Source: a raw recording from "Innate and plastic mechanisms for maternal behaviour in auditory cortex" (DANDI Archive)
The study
The authors image calcium in excitatory or inhibitory neurons of the auditory cortex of female mice while playing pure tones, recorded pup distress calls, or calls morphed to be faster or slower. Virgin females are followed before and during co-housing with a mother and litter, to ask how much sensitivity to pup calls is innate and how experience and oxytocin shape it.

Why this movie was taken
It is one of many raw recordings, made to compare responses across stages of co-housing; it was not chosen for what it shows and may be uneventful. Mouse NV54 (C57BL/6), an initially pup-naive virgin, is imaged in vivo 6 days after she first retrieved pups. Pup calls with changed intervals between syllables were played, but sound times are not stored. One grey panel shows a calcium indicator (type not recorded) in excitatory neurons; a cell brightens as calcium rises with firing. The clip is raw frames 395-628 of 1220, about 0.26 s apart, 0 to 59.14 s. It is a 3-frame running mean (0.8 s), lightly smoothed, with fixed contrast and gamma 0.7; brief events are blurred in time. Motion and bleaching are not corrected. No scale; the view may be rotated or mirrored.

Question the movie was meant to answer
Which excitatory neurons, if any, change in brightness while morphed pup calls are played, when, and do they change together or separately?

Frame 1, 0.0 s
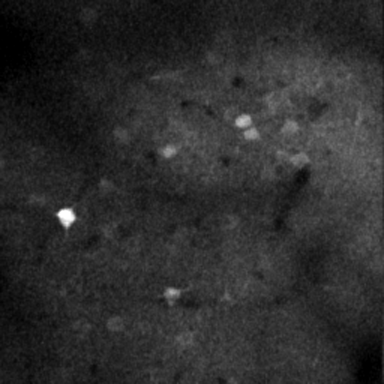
Excitatory neurons of the auditory cortex, which receive sound-driven input from the thalamus and from each other, are being watched here in a virgin female that began retrieving pups six days ago. When such a neuron fires, voltage-gated channels admit calcium, which the indicator binds and reports as brighter fluorescence; pumps and exchangers then clear it, so a burst outlasts its spikes. In other work, cortical responses to natural sounds can be sparse and differ widely even between neighbours [PMC5830453], and oxytocin promotes plasticity in the virgin auditory cortex for recognising pup calls [PMC8387235]. Morphed calls test whether these cells care about the timing between syllables.

At this moment only a handful of somata stand out: one very bright cell with stubs of dendrites, a dimmer cell with similar processes, a touching pair and a few others. Many more are barely above the neuropil, the mesh of labelled axons and dendrites that gives the diffuse glow. Dark, elongated gaps are probably blood vessels, which exclude indicator and block light.

One frame cannot separate recent firing from resting calcium or indicator amount. The brightest cell is at the display's ceiling, which would hide a dark nucleus, so its even fill does not tell whether it is full of calcium or simply expresses heavily. The faint rings nearby fit cytoplasmic indicator around an unlabelled nucleus. Only changes over time will reveal activity.

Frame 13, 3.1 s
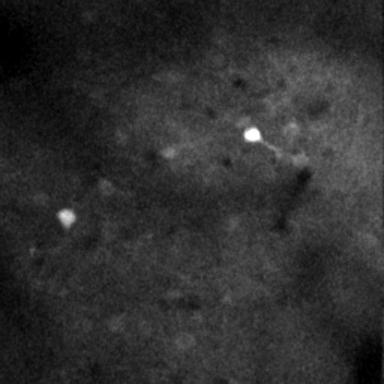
The lower cell of the touching pair has started firing strongly, while its partner and several other neurons are recovering from activity that probably preceded the clip. It brightens from about 1.5 s, is near the display's ceiling by 2.6 s and stays there, a climb that suggests a train of spikes rather than one. A process running toward the vessel lights up with it, probably a dendrite where back-propagating spikes open calcium channels, although synaptic input could contribute.

Its partner fades over the same seconds, as do the brightest cell and, almost to background, the dimmer cell with processes. These declines fit calcium clearance after earlier firing, so heavy expression alone does not explain the brightest cell, as I suggested. Slight tissue movement may add to some dimming, but cannot readily make touching neighbours change in opposite directions. Adjacent cells are therefore active separately here; without sound times, neither change can be tied to a call.

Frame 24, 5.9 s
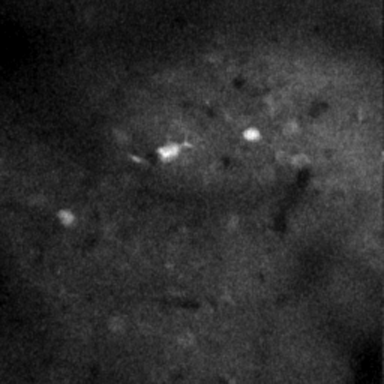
A second excitatory neuron now fires strongly as the first winds down, so these two cells are active in sequence rather than together. This neuron was a dim soma at 3.1 s. It starts to rise by 3.6 s, about 2 s after the first cell, climbs steeply to 4.1 s, peaks near 4.6 to 4.9 s and is dimming by 5.9 s. Several thin, branching processes light up with its soma, probably dendrites invaded by back-propagating spikes. A segment beyond the adjacent dark gap behaves differently: it brightens slowly from about 4 s and is still rising at 5.9 s while the soma fades. Such opposite timing suggests another cell's process, although a small focus shift could also expose it.

In the first cell, the process fades by about 4.9 s, while the soma, at the display's ceiling until about 4.6 s, dims later. Thin dendrites have more membrane per volume, so their pumps probably clear calcium faster, though focus may contribute. The initially brightest cell keeps declining, with no sign of new firing. The stagger could reflect different sound preferences or spontaneous activity.

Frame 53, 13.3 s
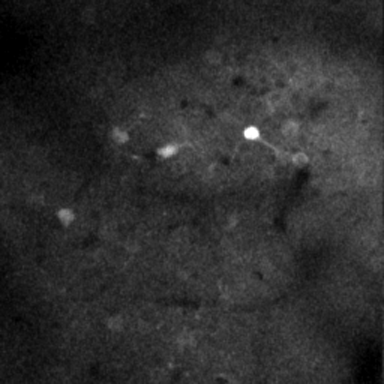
The first two neurons each fire a second time, in reverse order, which argues against a fixed sequence linking them. The second neuron had been dimming, brightens again between about 9 and 9.7 s, and then fades. The first keeps recovering until about 11.3 s, is rising by 12.0 s, roughly 10 s after its first burst began, and is near the display's ceiling by 12.8 s. Its process toward the vessel lights up again, as does a fainter one, as expected if back-propagating spikes fill its dendrites repeatedly.

A third excitatory neuron, across the dark gap from the second, climbs gradually from about 6 s with a thin process, peaks near 9.7 s just as the second neuron re-fires, and is fading but still raised at 13.3 s. The segment beyond the gap peaks near 6.9 s and has halved by 8.7 s; the second neuron's new burst hardly relights it, so it probably belongs to another cell. Fine processes without visible somata come and go lower in the tissue between about 7 and 10 s, and a curved one at the far edge flashes brightly from 11 to 12 s; these may be neurites of out-of-plane cells, though a focus shift could contribute. The isolated soma farthest from this group stays nearly steady apart from a small rise near 11.5 s, so activity remains cell-specific.

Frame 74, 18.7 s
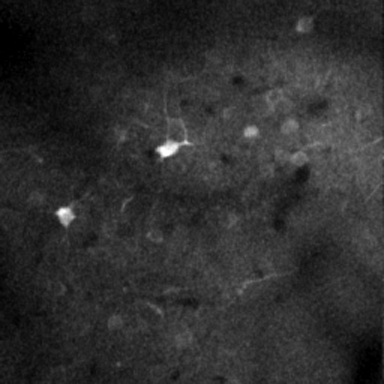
Activity now spreads across the tissue: three separated excitatory neurons fire within about 3 s, while the first neuron stays out and recovers. A soma near the edge of the field, previously lost in the background, brightens between about 16.1 and 17.2 s along with a curved process. The isolated soma, fading slowly until then, rises sharply between 16.9 and 17.9 s and fills its dendrites, so it had been quiet rather than unable to respond. The second neuron, dim since about 15 s, then fires a third time by 18.7 s, relighting the same fan of branching dendrites seen in its first burst, now slightly brighter. Repeated filling of the same branches fits back-propagating spikes from the soma.

Separate thin neurites and a faint ring-shaped soma also appear by 18.7 s. With the vessel gaps largely unchanged, focus alone is unlikely to explain this. The clustering suggests a shared drive, perhaps a call or a change in brain state, but onsets are staggered by roughly a second. The first neuron's dendrite again fades before its soma, supporting faster dendritic clearance.

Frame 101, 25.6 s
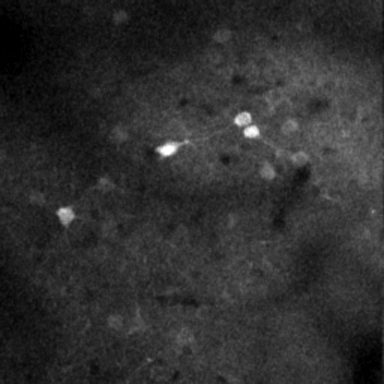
Activity passes through several excitatory neurons, and the touching pair, opposed early on, ends the interval with both cells bright. A neuron beside the vessel fires from about 19.2 s and peaks near 20.2 s; its long thin process loses half its signal in about 1 s while the soma takes about 2.5 s, and here the soma stays below the display's ceiling, so faster clearance in thin neurites is well supported. The isolated neuron fires again in the same second, rising from 19.5 to 20.2 s with its dendrites relit, although a small tissue movement deepens the dip before it; it then decays. The ring-shaped soma peaks near 22.3 s.

The first neuron starts rising at about 21.8 s, again roughly 10 s after its previous burst began, and peaks near 24.6 s with its process toward the vessel. The second neuron fires a fourth time from about 22.3 s, relighting its dendrites. The isolated neuron's dim neighbour brightens from 23.8 s with a process of its own. The first neuron's partner is dark until about 25 s, some 3 s after the first neuron started, then is bright by 25.6 s along with a thin process that is probably its own, since it was missing when the second neuron peaked.

Such overlap could reflect shared input, recurrent excitation or chance.

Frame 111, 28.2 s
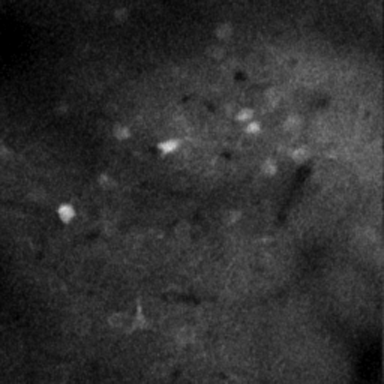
Another excitatory neuron joins the wave. Near the lower horizontal dark gap, a pyramidal-shaped cell, faint at 25.6 s, is bright by 26.1 s with an upright process and basal branches, then fades from 26.9 s. A neighbour brightens weakly in the same window, dark-centred as expected when the indicator is excluded from the nucleus. The isolated soma also rises again, peaking near 26.1 s, and fine neurites flicker on nearby, so these cells may share a brief drive, though a call cannot be distinguished from spontaneous activity.

The thin process between the touching pair and the bright neuron fades by 26.4 s while the pair's somata stay bright, consistent with faster clearance in thin neurites. The pair then dims, the upper cell losing about half its signal between 26.1 and 27.4 s. Most of this fall comes before the tissue starts to shift at about 27.6 s, so calcium removal explains it better than focus. After that the upper cell hardly changes, while somata alter in outline and dim ones appear elsewhere, which the depth change may explain. The isolated soma dims moderately and its dendrites drop out.

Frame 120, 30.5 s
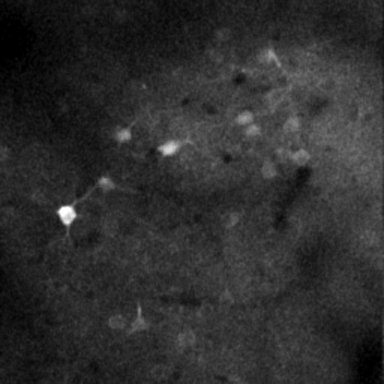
The isolated excitatory neuron fires another strong burst, probably just after the dim neighbour beside its dendrite has fired. The neighbour brightens about fourfold between 27.9 and 29.2 s, while the tissue slides and blurs. Focus may help expose it, but it stays bright after the tissue has largely returned by 29.7 s and lights a process of its own, so a real calcium rise is likely. The isolated soma dips to 29.5 s, then jumps by 30.2 s to near the display's ceiling, and processes light up on opposite sides; calcium entry explains this better than focus, because the tissue is sharp again before the jump.

One of these dendrites runs to the neighbour, which does not brighten further when the isolated neuron fires, so nothing shows that one drives the other. The process may simply pass close by; the image cannot show a synapse. The third neuron also grew clearer with the shift and dims as the tissue returns, which favours focus there.

Far away, a process with a possible soma also brightens by 30.2 to 30.5 s, perhaps sharing a brief input or coinciding by chance. In the touching pair the lower cell fades slightly while its partner holds steady until about 30.2 s.

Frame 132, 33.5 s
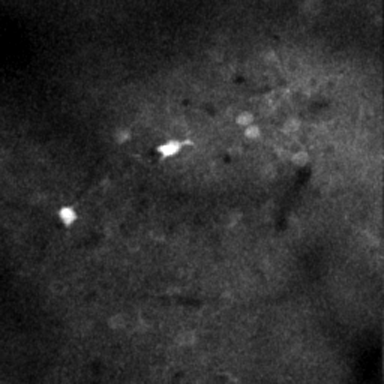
Activity shifts from the isolated neuron back to the second neuron, and both cells of the touching pair join in within about half a second. The second neuron holds fairly steady to 31.5 s, begins rising by 32.0 to 32.5 s and is near the display's ceiling by 33.0 s with its short dendrite lit, fitting a new burst with back-propagation. The pair fades to 32.5 s, then both cells brighten by 33.0 s, the first neuron again about 10 to 11 s after its last rise began. The tissue moves little meanwhile, so a focus change is unlikely to explain the rise. The pair, opposed early on, can therefore be co-active, perhaps through shared input or chance.

The distant process near the field's edge peaks at about 31.0 s and fades by 32.5 s, a brief event. Fine neurites deep in the field flash around 31.0 to 31.5 s. The isolated soma stays bright while its dendrites fade, again fitting faster dendritic clearance. Its neighbour fades steadily to about a third of its brightness with the tissue nearly still, as expected if it is clearing calcium after its own burst.

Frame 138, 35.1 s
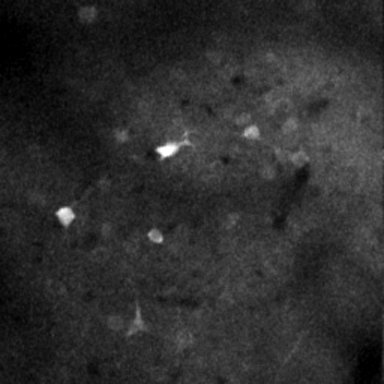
Three more excitatory neurons join while the second neuron stays highly active. A dark-centred cell in the middle of the tissue, barely visible at 33.5 s and probably the ring-shaped soma active near 22 s, starts up at 33.8 s and is bright by 34.3 s with an upright process. The process is nearly gone by 35.1 s while the soma stays bright, again fitting faster dendritic clearance. The pyramidal-shaped cell near the lower horizontal gap, probably the one active near 26 s, follows about 1 s later, clear by 34.8 s with its upright process relit. A faint soma near the field's edge rises over the same half second with the tissue nearly still, so it is probably firing too. These staggered, local rises suggest separate bursts, though a shared slow drive is possible.

The touching pair diverges again: the upper cell fades from 33.8 s while the first neuron brightens to about 34.6 s, lighting its process toward the vessel, then dims. Their co-activity was therefore brief, not tight coupling. The second neuron's soma stays near the display's ceiling, hiding any further rise, but its dendritic branches remain lit, suggesting continued firing. A thin neurite near the opposite edge also appears.

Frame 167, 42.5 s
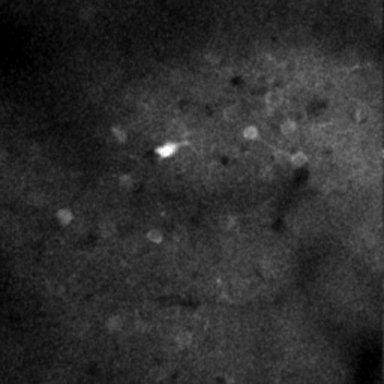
Most of the recently active excitatory neurons now go quiet, while the second neuron fires again. The isolated soma dims gradually through 42.5 s and the pyramidal-shaped cell is nearly lost by 37.6 s, which fits pumps and exchangers removing calcium without strong new firing. The mid-tissue dark-centred cell also fades until about 41.2 s, then roughly doubles by 42.0 s, a small new burst.

The second neuron's soma and dendrites dim by about a third to 37.1 s, partly during a slight tissue movement. The soma is back near the display's ceiling by 37.9 s, its branches relight by about 38.4 s, and it stays bright through 41.2 s, so renewed bursts, rather than slow clearance alone, probably sustain its calcium. Between it and the isolated cell, a previously faint dark-centred soma appears with short processes at 38.9 s, outlasts them and is slightly dimmer by 42.5 s, which suggests a modest burst at about the same time.

A long thin neurite flashes from 37.1 s, peaks at 37.6 s and is gone by 39.4 s, together with finer ones nearby and the second neuron's new burst. The first neuron recovers until about 42 s, then brightens again by 42.5 s, once more about 10 s after its previous rise, with little response from its partner, further evidence against fixed coupling.

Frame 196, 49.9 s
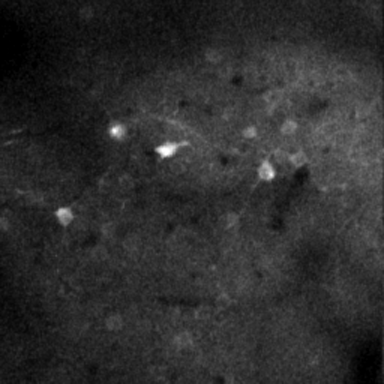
Firing passes from the first neuron to a new staggered wave. The first neuron keeps rising to a peak near 45.1 s, when its process toward the vessel is brightest. That process has faded by 46.1 s while the soma declines through 49.9 s, again fitting faster dendritic clearance. The soma near the far end of the process barely responds, so nothing shows that one drives the other.

The isolated neuron decays until 47.4 s, then fires by 48.6 s, filling its soma and dendrites just as fine neurites flash across the tissue. By 49.9 s two more neurons have joined: one next to the vessel, with processes at both poles, and a formerly faint soma beyond the second neuron. A long curved neurite lights up with them, its parent cell unclear. The vessel gaps hold steady, so focus alone is an unlikely cause.

The second neuron dims at 45.1 and 48.6 s but recovers each time, suggesting repeated bursts. The clustering after 47.4 s could reflect a shared drive, from a call or spontaneous activity.

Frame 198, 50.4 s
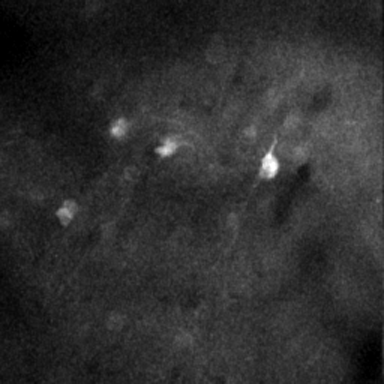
The neuron beside the vessel keeps firing, but tissue movement makes the last part of its calcium rise hard to measure. Its soma has climbed steadily since about 49.2 s and gains roughly another 40% between 49.9 and 50.2 s while the tissue is still sharp, with its lower process visible and the upper one beginning to show. By 50.4 s the soma is near the display's ceiling and the upper process is lit along its length, as expected if back-propagating spikes invade a dendrite. However, small dark gaps elsewhere vanish and other somata look smeared or doubled, so a focus shift may have exposed more of this cell.

The second neuron, the soma beyond it and the isolated neuron all look dimmer at 50.4 s. A simultaneous drop within about a quarter of a second is too abrupt to credit to calcium clearance alone. Their doubled outlines probably come from averaging displaced frames, so they do not indicate newly active neighbours, and neither coordinated silencing nor the loss of the long curved neurite can be inferred.

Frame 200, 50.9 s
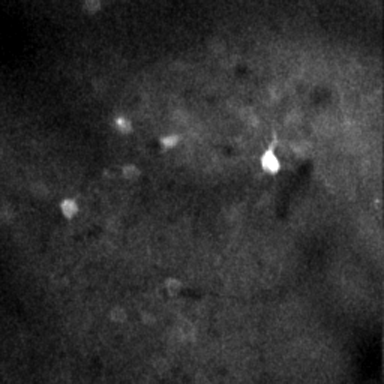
The tissue now sits displaced by roughly half a cell body and at a slightly different depth, so this interval mostly shows a new set of neurons in the imaging plane rather than a new wave of firing. The isolated neuron regains a single outline by 50.9 s, supporting the earlier reading that its doubling came from averaged displaced frames. The small vessel gaps return, and several dim, often ring-shaped somata appear together, including one by the lower horizontal gap. Their joint appearance with the gaps fits cells at resting calcium coming into focus.

The neuron beside the vessel is the best candidate for real activity: its soma climbs through 50.7 s and is saturated by 50.9 s, continuing a rise that began while the tissue was still, whereas the second neuron looks smaller and dimmer. A continuing burst is likely, but the plane may also now cut through the middle of its soma. Its lower process vanishes while the upper one stays visible but blurs, so the usual faster dendritic clearance cannot be assumed here.

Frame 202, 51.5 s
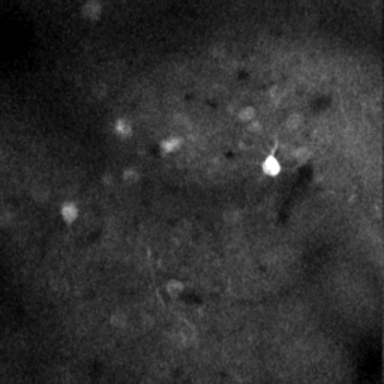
The neuron beside the vessel still holds high calcium, and this looks more like real firing than a favourable focus. Its soma stays at the display's ceiling through 51.5 s although the tissue is sliding back, and its upper dendrite, doubled at 51.2 s by averaging displaced frames, resolves into one lit process. Saturation hides whether it is still firing or only beginning to clear calcium.

Several dim somata near this neuron, some ring-shaped, sharpen by 51.5 s together with the small dark gaps, so most are probably resting cells coming into focus rather than newly recruited ones. Two of them lie where the touching pair was. The upper one, the partner, was invisible before the tissue moved and brightens steadily from 50.9 s, so it may carry some new calcium, but the changing depth prevents a firm reading. The isolated neuron's soma is nearly unchanged, with no clear new burst.

A long thin neurite near the lower horizontal gap emerges faintly at 51.2 s and is clearer at 51.5 s. It starts to show before the small gaps sharpen, so a brief calcium rise is possible, but the movement could equally have exposed it.

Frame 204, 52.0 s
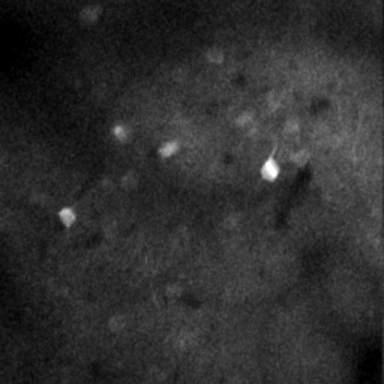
The neuron beside the vessel probably stops adding calcium as fast as it clears it, although another depth shift blurs the evidence. Its soma, fully saturated at 51.5 s, shows graded brightness toward its lower edge by 51.7 s and still does at 52.0 s, while its upper dendrite stays lit. This fits the start of clearance with little new firing, but a slightly different slice through the soma would look similar.

Many of the other changes could be focus. The small dark gaps blur as the nearby dim somata soften, and another faint, ring-shaped soma appears farther up the tissue at 52.0 s; whether it is entering the plane or starting to fire cannot yet be told. The isolated neuron's soma becomes more sharply angular and slightly brighter, and a thin process toward its dim neighbour is faintly visible again, but a new burst is not established. The long neurite near the lower horizontal gap weakens as the gaps blur but does not vanish, so movement probably contributes and a calcium rise remains possible.

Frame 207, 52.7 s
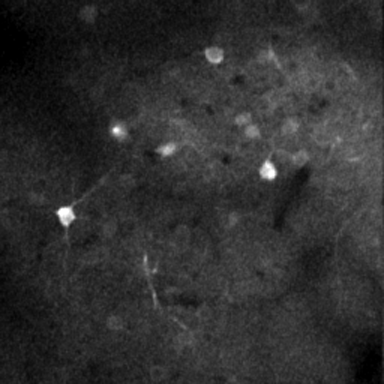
The isolated neuron probably fires another burst, and a ring-shaped excitatory cell farther up the tissue brightens over the same half second. The isolated soma climbs steadily to near the display's ceiling by 52.7 s. Its process toward the dim neighbour relights from 52.2 s and a thin one on the opposite side follows, as expected if back-propagating spikes fill its dendrites. The neighbour itself does not brighten, so it is not visibly recruited.

The ring-shaped cell brightens more than threefold in under a second, far more than the other dim somata, so it is probably firing. A branched neurite above the lower horizontal gap, probably the one that showed briefly at 51.5 s, brightens to about twice that level, its parent cell unseen. The soma beyond the second neuron, active before the tissue moved, regains its earlier brightness, as does, weakly, the process with a possible soma near the far edge; the first neuron also rises a little. Small dark gaps sharpen at the same time, so returning focus exaggerates all these rises and may fully explain the last ones; a shared drive is possible but not shown.

The neuron beside the vessel stays bright while its upper dendrite dims, fitting faster dendritic clearance or a different slice.

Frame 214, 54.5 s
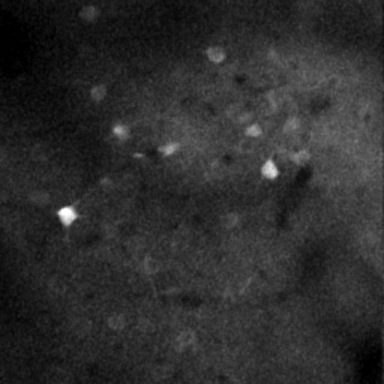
Most excitatory activity winds down over this interval, while one new neuron probably starts up. A rounded soma above the isolated neuron's region, at background until 53.8 s, brightens about threefold by 54.5 s and is still rising. Because the tissue is shifted by only a pixel or two and has passed through similar positions without showing it, a modest burst explains this soma better than focus, though a depth change cannot be excluded.

The branched neurite above the lower horizontal gap fades most, from bright at 53.0 s to barely visible by 54.5 s, while the ring-shaped cell farther up and the soma beyond the second neuron dim more gradually. The isolated neuron's soma stays near the display's ceiling, at its highest near 53.5 s, as its two processes weaken, again fitting faster dendritic clearance; its saturation could hide the start of somatic decline. The neuron beside the vessel loses a little brightness, consistent with slow calcium removal after its long burst.

The imaging plane also drifts, so these declines cannot be credited to pumps and exchangers alone. Short neurites appear too, one sharpening gradually from 53.0 s and another emerging near 54.3 s; whether they carry calcium rises is unclear.

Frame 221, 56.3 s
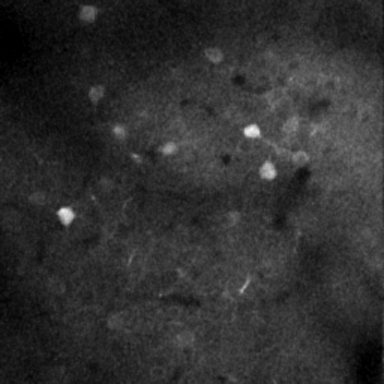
A new burst begins in the first neuron, judging by its place and its process toward the vessel. Its soma edges up before 55.0 s, rises clearly from about 55.6 s and nears the display's ceiling by 56.3 s. The process lights up by 55.8 s and strengthens, as expected if back-propagating spikes open dendritic calcium channels. The small dark gaps sharpen from 55.3 s, so improved focus may add to this, but the nearby neuron beside the vessel dims slightly meanwhile. The soma at the process's far end only shows a clearer ring, giving no sign of recruitment.

A soma near the edge of the field, already faintly visible, doubles between 55.0 and 56.1 s with the tissue almost still, so a second neuron probably fires in the same seconds. The rounded soma above the isolated neuron's region reaches its peak near 55.0 s and then holds or eases slightly, the fast rise and slow decline expected of a modest burst. A short neurite above the lower horizontal gap brightens alongside, and other thin ones appear by 56.1 to 56.3 s; brief calcium rises or the changing plane could explain them. The isolated neuron dims and loses its processes, consistent with clearance.

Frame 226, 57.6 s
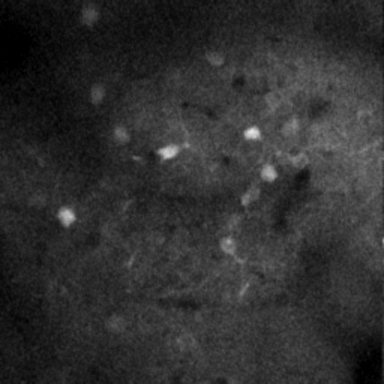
A new, staggered-looking wave begins as the first neuron's burst ends. An excitatory neuron beside the small dark gap, the second neuron by its position, edges up by 57.1 s and by 57.6 s is at about half the level of its strongest earlier bursts and still climbing, with a branching process lit beside it, as expected if back-propagating spikes open dendritic calcium channels. Lower in the tissue, a dark-centred cell appears by 57.3 s and brightens with its own process, and a weaker pair of rounded profiles emerges just below the neuron beside the vessel.

The first neuron peaks near 56.8 s and its soma dims from about 57.3 s while its process mostly fades, again fitting faster dendritic clearance. The isolated neuron keeps declining, so the new activity is selective.

The tissue shifts slightly and one small gap blurs as another sharpens, so a depth change may expose some of these cells, especially the weaker pair. Focus alone less readily explains the second neuron's clear rise. A long neurite beyond the first neuron's process also appears, its parent cell unclear. Shared drive is possible but unproven.

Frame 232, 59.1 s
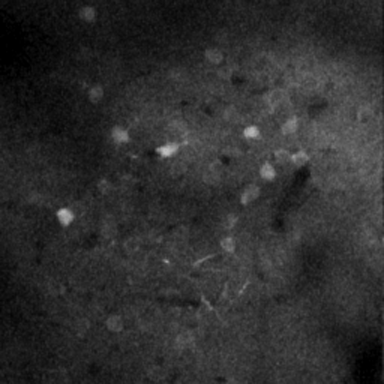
The wave breaks into brief, separate bursts as the clip ends. The lower dark-centred excitatory neuron peaks near 57.9 s, then its process is nearly gone by 58.9 s while its soma dims more slowly, the same order of clearance seen in other cells. The first neuron also fades, but the second stays bright as its branches weaken slightly. Across the dark gap from it, a soma that is probably the third neuron brightens by about 58.6 s with a short process, suggesting a modest late burst.

Fine neurites lower in the tissue appear in turn: one is brightest around 58.1 to 58.4 s and then fades, two others emerge from 58.1 s, and more show near the lower gap by 58.9 s. Their staggered timing hints at local calcium rises, but the vessel gap and several resting somata sharpen too, so a depth change probably contributes.

Across the clip, excitatory neurons fired selectively in changing, occasionally overlapping combinations; without sound times, none can be assigned to a call.

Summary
Excitatory neurons in this auditory cortex fire in bursts that admit calcium, which brightens the indicator until pumps and exchangers clear it. Their somata and processes brighten selectively, in combinations that keep changing. The first neuron, the lower cell of a touching pair, rises from about 1.5 s as its partner fades, and the second neuron follows from 3.6 s. Both re-fire by 13.3 s, in reverse order. Between 16 and 19 s an edge neuron, the isolated neuron and the second neuron rise in turn, and near 20 s the isolated neuron fires again with a neuron beside the vessel. The second neuron and the touching pair overlap near 25 s and again at 33 s. The second neuron then stays bright to about 41 s, probably through renewed bursts, while most others decline. Another staggered cluster begins after 47.4 s, including the isolated neuron and one beside the vessel. The tissue slides by about a third of a cell body near 28.7 s and about half of one near 50.8 s, which makes some rises uncertain. The first and second neurons brighten again between 55 and 58 s, and finer, separate events end the clip.

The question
The movie answers this partly. About fifteen excitatory neurons change convincingly, most clearly the first neuron (rises starting near 1.5, 11.4, 21.8, 32.6, 42.2 and 55.6 s), the second (3.6–4.6, 9–9.7, 17.9–18.9, 22.3–23.6, 32.3–33, 37.4–38.1 and 57–58 s) and the isolated neuron (16.9–17.9, 19.5–20.2, 25.1–26.1, 29.7–30.7, 47.9–48.9 and 51.8–53.5 s). They mostly change separately: among nineteen cells and processes followed throughout, the typical pair is uncorrelated, and outside the two movement episodes their rises coincide no more than chance predicts. The touching pair is co-active at 25.6 and 33 s, yet at 42.5 s only its lower cell is clearly visible. Changes at 50.4–52.0 s are confounded by tissue movement, and returning focus may enlarge those to 53 s. Because sound times are missing, the movie cannot show whether any burst was evoked by a morphed call, depended on syllable timing, or arose spontaneously.

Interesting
1. The first neuron is almost clocklike: its rises begin about every 10 s through most of the clip, while no other cell here repeats so regularly. In a recording of the same mouse five days earlier, also with interval-morphed calls, a cell at the matching place beside the same vessel also fires about every 10 s; no cell does so in its tone recording before co-housing or in morphed-call recordings from two other mice. A repeating sound schedule or an intrinsic rhythm could each explain it. The rhythm is fairly sure, its cause unknown. Stored sound times or silent periods would decide.

2. Thin processes often fade before their somata, even where somata are not saturated: half the signal is gone in about 1 s in the process but 2 to 2.5 s in the soma, in the neuron beside the vessel near 20 s and the edge neuron near 17 s. In mouse visual cortex, indicator signals are likewise slower in somata than in dendrites [PMC6974354]. More membrane per volume may explain it; indicator buffering and focus could contribute. Fast, multi-plane imaging with a calcium-insensitive reference label would test this.

3. The touching neurons switch between opposite and joint activity, so proximity does not set fixed coupling. They may share some inputs but not others, or overlap by chance. The switching is fairly sure, its cause unknown. Paired recordings and many timed repeats of each call would separate these possibilities.

